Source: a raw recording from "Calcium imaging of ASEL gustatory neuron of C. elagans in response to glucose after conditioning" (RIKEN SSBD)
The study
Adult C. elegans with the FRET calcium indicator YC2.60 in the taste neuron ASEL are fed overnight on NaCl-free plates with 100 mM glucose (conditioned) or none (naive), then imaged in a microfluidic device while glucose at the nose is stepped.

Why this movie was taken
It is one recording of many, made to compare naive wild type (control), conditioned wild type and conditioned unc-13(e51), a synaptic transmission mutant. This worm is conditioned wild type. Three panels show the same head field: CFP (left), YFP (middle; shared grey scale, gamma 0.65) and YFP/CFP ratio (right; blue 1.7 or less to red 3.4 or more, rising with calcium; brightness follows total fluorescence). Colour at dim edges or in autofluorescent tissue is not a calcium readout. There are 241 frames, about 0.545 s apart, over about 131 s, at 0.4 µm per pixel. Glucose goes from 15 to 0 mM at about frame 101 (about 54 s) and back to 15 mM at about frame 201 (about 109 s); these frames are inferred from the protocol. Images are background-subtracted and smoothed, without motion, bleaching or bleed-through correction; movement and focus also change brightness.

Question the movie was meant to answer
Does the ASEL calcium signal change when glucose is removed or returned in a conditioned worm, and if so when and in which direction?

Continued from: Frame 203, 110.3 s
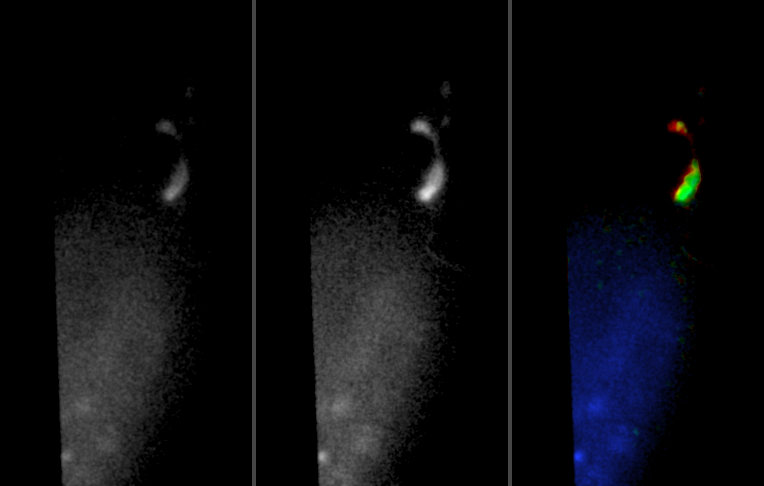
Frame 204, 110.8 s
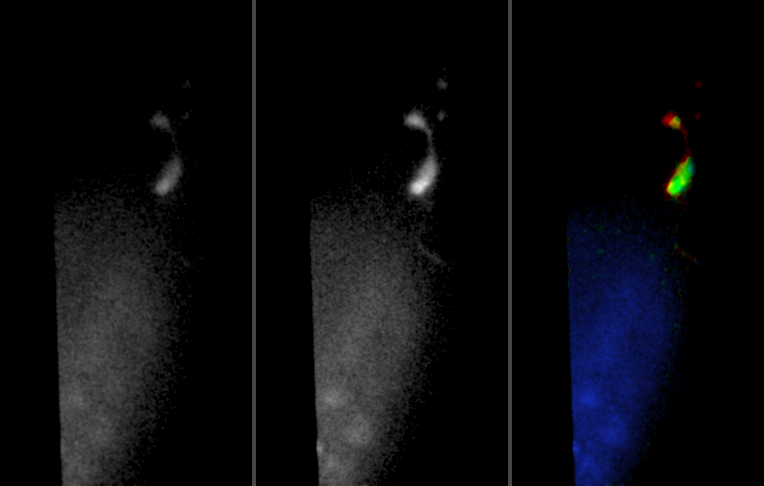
ASEL's cell body shows no clear calcium change in this half second, about 2 s after glucose was due back. Its centre holds near 2.5 to 2.6, so the decline from the long zero-glucose elevation has slowed or paused above the usual trough of about 1.9 to 2.2. Some calcium entry probably still offsets clearance, although YC2.60's slow calcium release would also stretch the tail, and one frame is too short to call a plateau.

The head moves forward and sideways, carrying ASEL with it. The cell body now has a higher ratio along one flank and a lower one along the other, a split that motion or channel misalignment explains better than a calcium gradient. The presumed axonal lobe is similarly divided, so its timing cannot be compared with the cell body's here.

Neither a rise nor an abrupt fall marks glucose return so far, but a response delayed by several seconds would not yet be visible.

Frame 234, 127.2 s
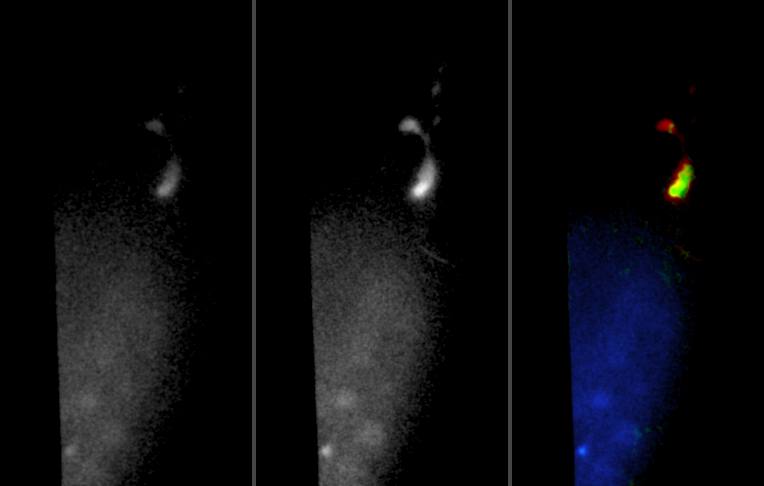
ASEL's calcium first finishes falling after glucose return, then starts cycling again around a raised level. The cell-body ratio reaches a low of about 2.35 at 112.4 s, climbs to about 2.8 at 116.3 s, peaks near 3.0 from 119.0 to 120.1 s, falls to about 2.5 at 123.4 s, and peaks again near 3.1 from 125.5 to 126.6 s before easing to about 2.8 at 127.2 s. Renewed depolarization probably admits calcium before clearance finishes. The 119 s peak accompanies a small head withdrawal, so focus may contribute, but ASEL sits in nearly the same place through the second fall and rise, CFP and YFP change in opposite directions, and the gut stays low.

The rise begins about 4 s after the inferred return, so a delayed response is possible. Yet it is no larger than spontaneous rises, and glucose removal was followed by a similar rise. In other recordings of this set ASEL instead sinks to its lowest level within 10 to 15 s of return and stays there for most of the remaining time; here it never gets below about 2.3, above its earlier floor of 1.9 to 2.0.

The presumed axonal lobe is high across its width at 121.7 s and trails the cell body's fall by just under a second.

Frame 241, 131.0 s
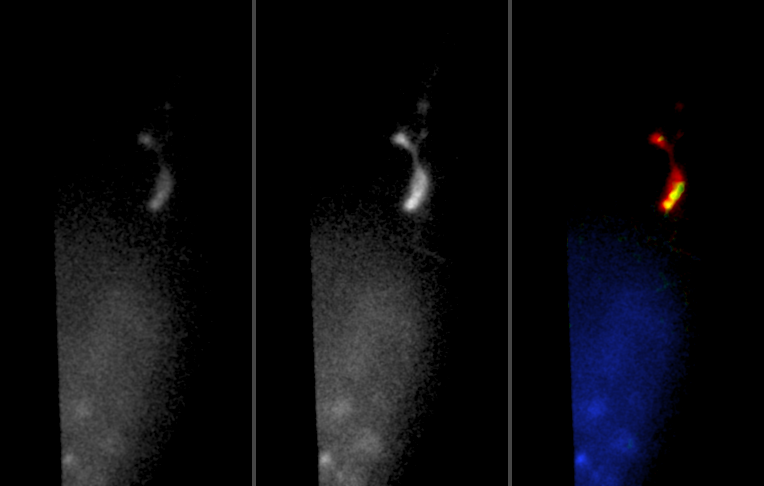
ASEL ends the recording with its calcium still raised and edging up again, about 22 s after glucose was due back. The cell-body ratio stays near 2.7 to 2.95 until 128.8 s. The nose-facing part then climbs above 3.2 by 129.4 s while the rear stays near 2.8 to 2.9, and by 131.0 s the rear has followed and the whole cell body is near 3.1. The gut stays low. Renewed depolarization probably admits calcium, perhaps first at the front, but the highest values hug the concave edge as the head withdraws, so misalignment and focus may exaggerate this lead. The presumed axonal lobe stays near the top of the scale.

In this conditioned worm, ASEL cycles in both 15 and 0 mM glucose, and neither step gives a clear, time-locked change. That sets it apart from other recordings of the set, including three conditioned worms, in which ASEL's ratio jumps within about a second of removal and sinks after return. A weak response here, or poor or late solution exchange at this nose, could explain the difference. The higher level since about 95 s could be delayed excitation from glucose removal or spontaneous change.

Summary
ASEL is a salt-sensing neuron whose dendrite samples the nose and whose axon synapses in the nerve ring. In other work, cGMP-gated channels in the cilium depolarize it and the L-type channel EGL-19 carries the signal to the cell body [PMC6401061]; pumps and exchangers then clear the calcium. Here YC2.60 shows an active neuron in a conditioned worm. In 15 mM glucose, the cell-body ratio wandered between about 2.0 and 2.7, then rose to 2.7 to 3.0 at about 20, 26 to 34 and 38 s, with a quieter phase near 2.0 from 46 to 50 s. A small rise to 2.4 came and was already falling before glucose removal (about 54 s). Calcium rose again from about 58 s, peaked near 3.0 at 67 s, and fell to 2.3 by 72 s. Cycling continued in zero glucose. The largest, longest elevation began near 93 s, peaked near 3.4 at 99 s, and was falling from 107 s, before glucose return (about 109 s). Calcium then reached 2.35 at 112 s, cycled with peaks near 3.0 to 3.1 at about 119 and 126 s, and was high at the end.

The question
In this worm, neither step gives a clear, time-locked change. After removal, the ratio falls to about 1.9 at 57.3 s, then rises about 4 s after the step and stays high until about 68 s; its size and duration match rises at 18 to 20 and 26 to 34 s, in constant glucose. After return, the fall had already begun about 2 s earlier, and the later rises are no larger than spontaneous ones. Five other recordings of the set, three conditioned, one naive and one unc-13, behave differently: ASEL's ratio jumps within about a second of removal, above its earlier peaks, and declines over 10 to 15 s after return. So ASEL can report both steps, upward on removal and downward on return, and this recording is an exception among those compared. The rise at 58 s and the fall near 109 s have those directions, but not the timing. Poor or late solution exchange, a weak response or masking by spontaneous activity could explain it; aligned averages across all worms are needed.

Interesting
1. ASEL cycles without a scheduled stimulus. One unc-13 recording also shows repeated large rises in zero glucose, which suggests that at least that cycling does not need normal synaptic release and may be intrinsic. Before removal, the unc-13 and naive recordings are calmer than the four conditioned wild-type ones, so conditioning or synaptic input may add to the activity. I am confident of the fluctuations, less so of their cause, because only one naive and one unc-13 worm were compared. Long constant-glucose recordings in all groups, with head movement tracked, would test this.

2. The presumed axonal lobe has a higher ratio than the cell body throughout (on average about 3.0 against 2.55). It trails the cell body's fall by 0.6 to 1.2 s near 22, 34, 55 and 122 s, but not near 40, 69 or 84 s, so a standing difference is better supported than slower axonal clearance. Confidence is moderate because the lobe's identity is inferred. Faster imaging with an axonal marker would test it.

3. Calcium remains raised after about 95 s, outlasting glucose return: it never falls below 2.3 again, although it had reached 1.9 at 91 s, as low as before. That late trough argues against slow drift of the reporter. Excitability might increase after tens of seconds without glucose. Confidence is low, because this prolonged rise occurs once here. Sham steps and varied zero-glucose durations would separate delayed excitation from chance.

